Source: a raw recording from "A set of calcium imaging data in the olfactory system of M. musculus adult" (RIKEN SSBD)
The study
Two-photon GCaMP imaging in living adult mice, from sensory neurons in the nose to mitral/tufted cells in the olfactory bulb, comparing activity during nasal airflow (natural breathing, artificial sniffing or continuous flow) and during odors at several dilutions.

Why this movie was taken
It is one trial of many, in a tracheotomized mouse under artificial sniffing (one cycle per 0.6 s, inferred). GCaMP3 reports calcium in mitral/tufted cells, probably their dendrites in glomeruli (inferred). The odor, guaiacol 1:1000, is read from the file label; exposure lasts 12 s. Onset was not recorded; about 55 s is an estimate from other sampled trials of the series. Both panels show the same 489 x 24 µm strip. Top: fluorescence (gray). Bottom: dF/F against the mean of 48-53 s, blurred by 4 µm; black no change, red +30%, yellow +80%, white +150% or more, blue -25%, cyan -50%. Frames are 0.110 s apart, each the mean of 3 scans, covering 48.0-75.9 s of an 81 s recording. No motion or bleaching correction; slow drift, or tissue moving in or out of the thin strip, can look like a signal change.

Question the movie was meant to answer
Does calcium in this strip change around the odor exposure or with the sniff cycle and, if so, where, when and in which direction?

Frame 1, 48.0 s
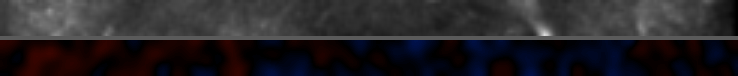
The strip crosses the mouse olfactory bulb, where mitral and tufted cells receive the nose's output. Known wiring: sensory neurons sharing one odorant receptor converge on one or a few glomeruli, where their glutamate excites the apical tufts of these cells, while periglomerular, short-axon and granule cells inhibit them. Spikes and synaptic input let calcium into the dendrites, and GCaMP3 brightens. Because the trachea is bypassed, a pump drives air through the nose about every 0.6 s. That airflow alone can pace the cells, since many sensory neurons also respond to mechanical pressure; guaiacol, expected near 55 s, should then excite some glomeruli and perhaps suppress others.

At this moment the cells are probably at their airflow-driven baseline. Hazy, brighter patches look like neuropil of fine, intermingled dendrites, probably parts of glomeruli, separated by dimmer tissue; one sharply bright process is probably a thicker dendrite, though brightness alone may reflect indicator level rather than activity. Calcium sits close to the 48-53 s mean: slightly above it in the neuropil toward one end, slightly below across much of the other half. These weak, broad differences could be a sniff phase, spontaneous activity, drift or noise, and a single frame cannot separate them.

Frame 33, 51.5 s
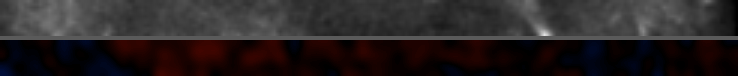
Before the odor is expected, the mitral/tufted cells already follow the pump: their calcium signal swings once per artificial sniff. In the broad neuropil between the far end (farthest from the bright dendrite) and the dim middle, fluorescence crests at about +3 to +9% at 48.4, 49.0, 49.5, 50.2, 50.9 and 51.4 s and falls to -4 to -8% between crests, with clear borders at both ends. The far end and the dim middle share this rhythm only weakly and add slower changes, rising together by about 5-7% near 48.5 and 50.2 s. At 51.5 s the broad neuropil is just past a crest, and the far end is slightly below its mean.

In other mice, tufted cells, and fewer mitral cells, lock to sniffing without any odor [PMC7378796], so air-driven sensory input is a likely cause. The pump may also shift the focus: the bright dendrite swings by about 10% either way at the same pace, although it hardly moves sideways. The rhythm is much weaker in the dim middle than in the broad neuropil beside it, so a uniform movement of the tissue does not explain it well.

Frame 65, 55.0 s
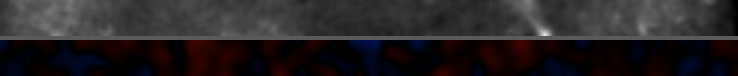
Mitral/tufted cells at the far end show a brief burst of calcium on top of the continuing sniff rhythm, then return to baseline. Their neuropil goes from about -3% at 52.8 s to +15% by 53.2-53.3 s and is back near the mean by 53.5 s. The neighbouring patch and the broad neuropil reach about +10% at the same moment, but they were due to crest then; they crest at +4 to +7% in most other cycles of this interval. The extra calcium therefore belongs mainly to the far end.

Many dendrites rising together in one region suggests common synaptic input or synchronized spiking, probably spontaneous or from an unusually effective air pulse; the quick fall fits brief calcium entry, then clearance. A regular, equal response to every air pulse cannot explain the far end's burst, although it describes the broad neuropil well. The bright dendrite is no brighter than in other cycles, which argues against a large tissue shift. With odor onset uncertain, a brief guaiacol response is possible, but no sustained one has appeared by 55.0 s.

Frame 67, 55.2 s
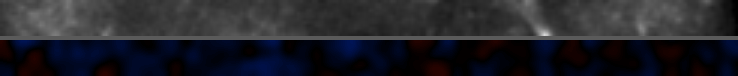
Mitral/tufted cells show no odor response here; across this fifth of a second they pass through the trough of one more ordinary sniff cycle. The broad neuropil goes from about +2% at 55.0 s to -3% by 55.2 s, shallower than the dips between earlier air pulses, and the far end, the middle and the bright dendrite are also slightly low. The previous crest was about a third of a second earlier, so the timing is as expected.

This shallow dip is probably not new inhibition by local interneurons. Calcium clearing between air pulses, together with a small pump-linked focus shift, is enough to explain it. If guaiacol has reached the nose by now, which is uncertain, it has not yet driven detectable excitation or clear suppression in these dendrites.

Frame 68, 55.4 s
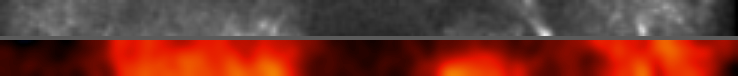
Mitral/tufted cells in three separate patches take up calcium almost together, probably the first response to guaiacol. In little more than a tenth of a second, fluorescence goes from near baseline to roughly 30-60% above it in the neuropil between the far end and the dim middle, in a smaller patch beside the bright dendrite, and in the neuropil beyond that dendrite. The rise begins from a sniff trough, just when the next air pulse was due. The far end and the dim middle gain only about 5%.

Sharp borders between strong and weak areas fit glomerular units: guaiacol-sensitive sensory neurons would release glutamate onto some tufts and not others, and the resulting spikes and synaptic currents would admit calcium. The far end, which carried the 53.3 s burst, is largely spared now, so this is not simply a larger version of that event. The bright dendrite keeps its place and changes little, which makes movement an unlikely cause. The timing matches the estimated onset, but an unusually strong air-driven burst is not excluded until persistence is seen.

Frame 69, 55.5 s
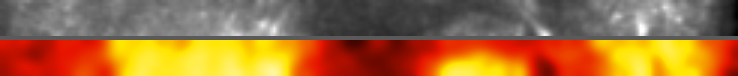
The mitral/tufted cells keep taking up calcium, and the response is now far larger than the 53.3 s burst. In 0.1 s the three leading patches climb from roughly 30-60% to about 80-100% above baseline. In the raw fluorescence, a rounded patch of neuropil beside the bright dendrite now stands out from dimmer tissue, as one glomerulus's tuft might. The bright dendrite still changes little, so the increase is not a general brightening.

The far end, which I called largely spared, has joined late, going from near baseline to about +30%; the dim middle rises less. Its sensory input may be weaker or slower to reach threshold, perhaps because its receptor binds guaiacol less well, and out-of-focus light from active neighbours could add to both weak rises. The steep climb fits sensory glutamate driving dense spiking and calcium entry faster than clearance, probably within one odor-laden inhalation. Guaiacol is now the likeliest cause, though persistence over later sniffs is untested.

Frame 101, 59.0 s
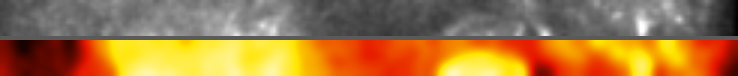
The mitral/tufted cells respond to guaiacol afresh at every sniff, riding on calcium that no longer returns to baseline in between. Over six cycles the broad neuropil crests at about +110 to +140% and falls to +75-90%; the rounded patch beside the bright dendrite swings nearly as much. The bright dendrite's own swing is no larger than before odor, while that of the broad neuropil has grown about fourfold. Tissue movement therefore cannot explain the pulses: each odor-laden inhalation probably brings new sensory glutamate and spiking. This persistence makes guaiacol the convincing cause.

Calcium is highest at 56.1-56.8 s, locally near +150%, then eases. Beyond the bright dendrite, crests fall from about +125% to +95% by 58.5 s. The far end keeps pulsing too, its crests fading from about +54% to +26% and its troughs to about +11%, which is where it stands at 59.0 s. It lags the broad neuropil by roughly 60 ms, as though its sensory input reaches threshold later in the inhalation. Out-of-focus light, suggested earlier, is therefore a poor explanation there. The dim middle climbs slowly to about +40% with little sniff rhythm. Sensory adaptation, local inhibition or both could produce these differences.

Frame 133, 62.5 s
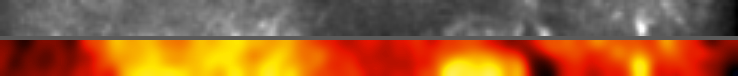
The mitral/tufted cells keep pulsing with each sniff, and the guaiacol response fades at different rates from place to place. In the broad neuropil the crests ease only from about +125% to +117% and the troughs from +75% to about +70%; 62.5 s happens to be a trough, so its +72% is no sudden loss. The rounded patch holds similarly, between about +80% and +115%. Beyond the bright dendrite, most neuropil loses more, its crests falling from about +79% to +67%, while one compact bright structure, perhaps a dendrite or soma, still crests near +100%. The far end persists with crests of about +25-34%.

If the odor is still present, as expected, this fits partial adaptation. In other mice, habituation of glomerular responses after a 30 s odor was traced to the sensory neurons rather than to their synapses [PMC4585128]; local inhibition, bleaching or slow depth drift may contribute here. The dim middle behaves differently: it falls from about +44% to +24% by 60.7 s while its neighbours lose little, then recovers part of that by 62.2 s. Scattered light is therefore a poor explanation for its signal, which probably follows slower circuit activity.

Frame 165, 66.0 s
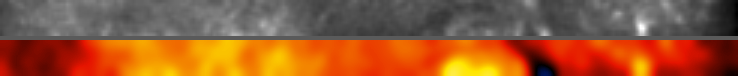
The mitral/tufted cells still respond to every guaiacol-laden sniff about 10 s after onset, with slow changes that differ between regions. Crests in the broad neuropil ease from about +116% to +108% and troughs from near +70% to +62%, where they stand at 66.0 s, itself a trough. The rounded patch still crests above +100%. The compact structure beyond the bright dendrite declines more, its crests falling from about +93% to +84%, and the far end pulses between about +10% and +39%.

The dim middle reverses its decline, climbing from about +30% to as much as +58% at 65.1 s, then easing to about +43%. It rises while the neighbouring neuropil slowly fades, further evidence against scattered light. Its dendrites may be gaining slow excitation or losing inhibition as neighbouring glomeruli adapt, although a small depth drift could also raise so dim an area.

The bright dendrite keeps its sniff-paced swing while its average sinks to just above baseline, so its latest trough reaches about -6%. Lateral inhibition, fading activity near it or a slow focus change could lower it; each dip recovers by the next crest, so it is not a lasting loss.

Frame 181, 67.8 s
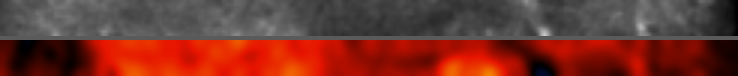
The mitral/tufted cells respond to the last guaiacol sniffs and then start to lose the response, probably because the odor has ended. Broad neuropil crests at about +107% at 66.3 and 66.9 s, matching the preceding sniffs. The next crest, at 67.4 s, reaches only about +74%, and by 67.8 s the signal is down to about +35%. The rounded patch follows, from about +100% to +40%. The break comes about 12 s after the first rise, as expected for this exposure.

The far end and the compact structure beyond the bright dendrite show no rebound at all at 67.4 s; the far end falls from +41% at 67.0 s to about +5%. Some odor probably still drove the sensitive neuropil in that last pulse, while drive elsewhere had already dropped below threshold. The fall from +74% to +35% within about a third of a second shows that calcium clears fast enough here to follow single sniffs.

The dim middle had peaked at +58% at 66.4 s and loses its response earlier, reaching about +20% by 67.8 s. It may be driven weakly, or be inhibited.

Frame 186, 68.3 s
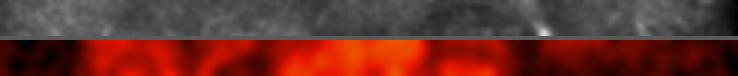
The mitral/tufted cells of the dim middle take up calcium again while most of their neighbours lose the guaiacol response. From about +20% at 67.8 s, their signal reaches about +43% by 68.1-68.2 s, nearly +50% beside the rounded patch, then eases slightly. That is about their usual level during the odor. Meanwhile the broad neuropil falls from about +35% to +20%, with one small crest near +33% at 68.1 s, the rounded patch to about +26%, and the tissue beyond the bright dendrite to about +10%. The far end stays near baseline.

The rise stops sharply short of the rounded patch. On the other side, an adjoining edge of the broad neuropil holds near +30-36% without sharing the rise. The middle is therefore probably a separate glomerular unit rather than merely tissue between glomeruli. My earlier idea that its drive was simply weak now looks incomplete. Odor offset may release its cells from lateral inhibition and let them rebound, or they may burst on their own. The bright dendrite dips at 67.9 s and recovers, but this is the same sniff-paced swing it has shown all along and does not explain the middle's rise.

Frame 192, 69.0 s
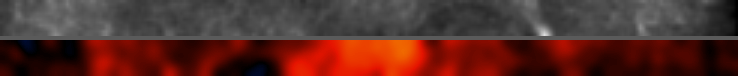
The mitral/tufted cells of the dim middle keep an after-response while the rest of the strip returns toward baseline. Their calcium eases from about +38% to +30% by 68.8 s, then climbs back to about +38%, and to nearly +50% beside the rounded patch. That patch sinks to about +17%, and the broad neuropil to about +10%, with one small spot near the middle just below baseline.

An after-response lasting more than a second, with a second rise, suggests that calcium entry continues. Release from lateral inhibition, lingering guaiacol at a sensitive receptor, or slow self-excitation of these cells could sustain it. Elsewhere, two weaker and steadier remnants stay near +20%: one in the patch beside the far end and one at the edge of the broad neuropil next to the middle.

The broad neuropil still crests slightly at 68.6 s, and the bright dendrite swings with the sniff as it did before odor. Air-driven input or pump-linked focus change could cause both, but neither carries the middle's slower changes.

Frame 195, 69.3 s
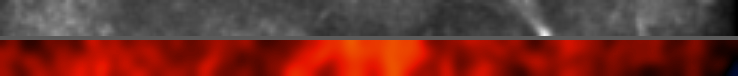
Mitral/tufted cells at the far end show a fresh burst of calcium while the weak sniff rhythm continues around them. The far end climbs over about 0.3 s from +3% to about +17%, although it barely changed at the previous crest after odor. Its size and speed resemble the 53.3 s burst, so spontaneous or unusually effective air-driven input may again be visible, though residual odor could contribute. The broad neuropil rises only to about +18%, slightly less than at its last crest, which fits an ordinary air pulse with the strong guaiacol drive gone.

The dim middle does not join this rise: it touches about +42% at 69.1 s, near +50% beside the rounded patch, then eases slightly. Its after-response therefore seems to have its own source, such as release from inhibition or lingering input.

The bright dendrite passes through another trough at 69.1 s and crests by 69.3 s, on its usual sniff schedule. The far end was already rising during that trough, so a uniform shift does not explain both.

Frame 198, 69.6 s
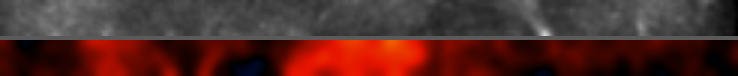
The far-end mitral/tufted cells end their brief burst, their neighbours enter another sniff trough, and the middle keeps its after-response. The far end peaks near +18% at 69.4 s and is down to about +4% by 69.6 s, so its burst lasted about half a second, like the one at 53.3 s. The patch beside it stays near +20%. The neuropil bordering the middle falls to about +3%, with a spot below its mean, and tissue beyond the bright dendrite to about +5%; these were at a crest 0.3 s earlier. The bright dendrite dims on the same schedule, so pump-linked focus change may add to the dip.

The middle holds about +40% until 69.5 s and eases to about +33%. With its neighbours near baseline, a raised stretch roughly 90 µm long stands out: the middle itself, sharply bounded by the rounded patch, plus an adjoining edge toward the far end that fades more smoothly. Both fit glomerular units. Continued excitation or release from inhibition confined to the middle could sustain its signal; scattered light could not.

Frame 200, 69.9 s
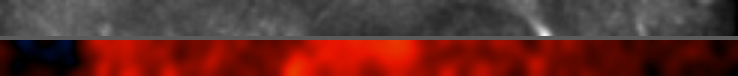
The mitral/tufted cells outside the middle reach another sniff crest, and this time the far end does not take part. The broad neuropil climbs from about +8% to +18% by 69.9 s, filling in its below-baseline spot, and tissue around the bright dendrite rises to a similar level. The far end instead slips to its mean, with a sharp border against the patch that stays above +20%.

A far end that bursts on one sniff and is silent on the next receives either variable input or its own local excitation, so its activity is not simply paced by the pump. In the broad neuropil, by contrast, crests keep recurring every 0.6 s and have nearly the size seen before odor, which fits air-driven input. The bright dendrite also gains about 15% in the last tenth of a second, so pump-linked focus change may contribute. The far end's opposite change rules out a uniform brightening, though not local movement.

The middle declines a little, to about +30%, slightly more even than before, and its after-response continues largely independent of these small swings.

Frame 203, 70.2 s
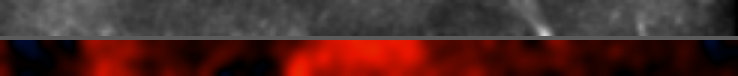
The mitral/tufted cells between the far end and the middle pass through the falling half of another sniff cycle, while the middle keeps its after-response. The broad neuropil eases after 70.0 s from about +17% to +6% by 70.2 s, and the spot bordering the middle returns to or just below baseline. Its lows at 69.0, 69.6 and 70.2 s are one sniff apart, so they are paced by the pump rather than spontaneous.

The pump could act through air-driven sensory input, as it probably did before odor, or through tissue movement. The bright dendrite swings on the same schedule, from about +26% at 70.0 s to +5%, with hardly any sideways shift, so a focus change or its own calcium could be involved.

The patch next to the far end holds near +20% and shows little of the swing, and the far end stays around its mean. The middle is near +30% at 70.0 s and about +27% at 70.2 s, so its slow after-response outlasts these cycles, although steady depth drift is not excluded.

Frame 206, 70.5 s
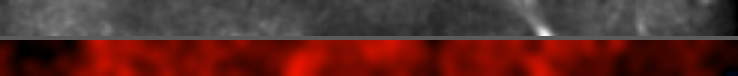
The mitral/tufted cells of the middle lose part of their after-response, while most of their neighbours reach another sniff crest. The middle falls over about 0.2 s from roughly +28% to +18%. Its edge toward the far end, a steadier remnant of the odor response, stays near +23%, so for the moment the edge is as bright as the middle or brighter.

Over the same time, the broad neuropil rises from about +6% to +15%, losing its low spot, and tissue around the bright dendrite rises similarly. The dendrite itself recovers to about +25%, one sniff after its last crest. This is the usual rhythm, so an air pulse may be exciting these cells while local interneurons inhibit the middle, or the middle's own excitation may be ending.

The middle has shown little tie to the sniff cycle since the odor ended, and its neighbours move the other way, which argues against a simple focus change. Local tilt cannot be excluded. Whether the middle stays low will help distinguish decay from a passing swing.

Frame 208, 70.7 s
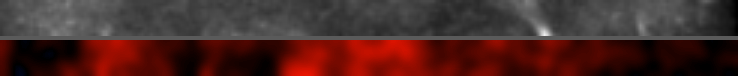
The mitral/tufted cells between the far end and the middle leave another sniff crest, while the middle stops falling and keeps a weaker after-response. The broad neuropil drops in two steps from about +15% to +7%, most where it borders the middle, where a dark spot returns as it did at 69.0, 69.6 and 70.2 s. The regular spacing confirms pacing by the pump, through air-driven input, focus change or both. Tissue around and beyond the bright dendrite fades too. The patch beside the far end holds near +20%, so the fall is not uniform.

The middle recovers only slightly, to about +21%, and its edge toward the far end stays about as bright. The fall by 70.5 s therefore did not reverse at once, and the middle's lingering excitation may be waning. Its small gain while neighbours fall could reflect reduced local inhibition, but tissue tilt with each pump stroke could also give opposite changes.

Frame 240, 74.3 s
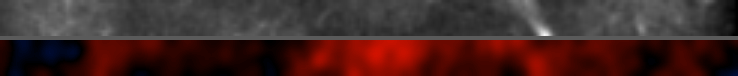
The mitral/tufted cells of the middle fire a series of slow calcium bursts several seconds after the main guaiacol response collapsed. From about +17% at 71.3 s, their dendrites climb to +36% at 71.6 s, dip, reach about +46% at 72.4-72.7 s (over +50% at the core), fall to +13% at 73.4 s, rise again to +34% at 73.9 s and stand near +20% at 74.3 s. My view that their excitation was simply waning was therefore wrong: it re-ignites.

The largest burst also brightens the fluorescence image as one patch about 70 µm across, sharply bounded by the rounded patch, which stays near +10%. The edge toward the far end does not join; it fades smoothly from about +20% to +8%, so it probably belongs to another unit. The bursts come 1.0-1.3 s apart and do not follow the small sniff swings that continue in the broad neuropil and the bright dendrite, so neither single air pulses nor pump movement explain them well. In slices, mitral cells sharing a glomerulus synchronize slow depolarizations through dendritic glutamate, and blocking inhibition promotes bursting [PMC11275187]. Similar self-excitation, waning inhibition or lingering odor could act here.

The far end stays around its mean, with no clear suppression.

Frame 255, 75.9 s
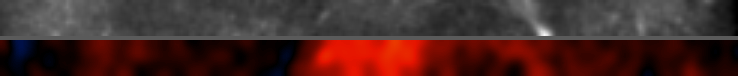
The mitral/tufted cells of the middle end the recording with calcium still raised about 8 s after the main guaiacol response collapsed. Their signal moves between about +15% and +26%, with small peaks at 74.5, 75.0 and 75.6 s, and climbs to about +30% by 75.9 s. The same patch, about 70 µm across, is involved, so one glomerulus may be starting another slow burst, but the movie stops before this can be told.

The small peaks are about a sniff apart and fall when the broad neuropil is at its troughs, near or just below baseline at 75.0 and 75.7 s. The middle may be inhibited during each air pulse while its neighbours are excited, or pump-linked tilt may give opposite changes; three cycles are too few to decide.

Elsewhere little of the odor response remains. The broad neuropil and the bright dendrite continue their weak sniff rhythm, much as before odor, and the patch beside the far end is still near +10%. The far end lies within a few percent of its mean, too close to call suppression.

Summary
Odor receptor neurons in the nose excite mitral/tufted cell dendrites within glomeruli of the olfactory bulb, while local interneurons shape the response. Before odor, much of the strip already fluctuated once per artificial sniff, by about 12% from trough to crest in the broad neuropil and only 3-4% in the rounded patch and dim middle; the far end added a brief burst of its own at 53.3 s (about +15%). From about 55.3 s, calcium rose steeply in three patches, to about +80-95% by 55.5 s and locally near +150% at 56.1-56.8 s. Guaiacol-driven glutamate release, spiking and calcium entry probably caused this. The cells then answered every sniff: the broad neuropil swung by nearly 50% on a raised average that eased from about +114% early to +88% late, and the rounded patch did much the same. Neuropil beyond the bright dendrite lost more than half of its response, and the far end kept pulsing weakly, with an average near +20-25%. Adaptation and local inhibition could both contribute. After a last weak crest at 67.4 s, about 12 s after onset, most regions lost their response quickly. The dim middle instead rose to about +43% at 68.1 s and burst irregularly until the end, most strongly at 72.6 s (about +46%).

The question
The movie answers both parts. For odor: calcium rises across the strip from about 55.3 s, strongest in three patches, persists for about 12 s and collapses after 67.4 s. Onset was not recorded, but three other trials of the same strip show nearly the same regions, sizes and duration. No convincing suppression appears. For the sniff cycle: calcium follows it clearly during odor. Nearly all fast variation in the broad neuropil then lies at 1.67 cycles per second, one per 0.6 s, and the swing grows about fourfold there and ninefold in the rounded patch, while that of the bright dendrite hardly changes, so movement cannot explain it. The far end and the tissue beyond the dendrite lag the broad neuropil by about 60 ms in all four trials. Before and after odor the same rhythm is weaker. Its uneven distribution fits air-driven input, known in other mice [PMC7378796], but a pump-linked focus change is not excluded, because the bright dendrite swings by 15-20% throughout.

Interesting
1. The middle follows the sniff weakly during odor, then bursts irregularly for at least 8 s after offset, about 1-2 s apart. The same area stays raised and bursts after offset in three other trials, at different times, so I am confident that this is activity of one unit rather than drift. The cause is open: release from lateral inhibition, self-excitation among cells sharing a glomerulus [PMC11275187], or lingering odor. Faster odor washout and local block of GABA receptors, glutamate receptors or gap junctions would separate these.

2. Glomerular regions respond at different times within the sniff, the far end and the tissue beyond the dendrite about 60 ms after the broad neuropil. I am confident of the lag, less of its source: weaker receptor binding, later inhalation flow or local inhibition. Imaging sensory terminals and dendrites together across concentrations would show where it arises.

3. The rounded patch and broad neuropil keep about 80% of their early response, while the neuropil beyond the bright dendrite keeps less than half. The difference recurs across trials, so random drift is unlikely, and sensory adaptation [PMC4585128] or cell type may set it. A dose series with a calcium-insensitive reference fluorophore would test this.

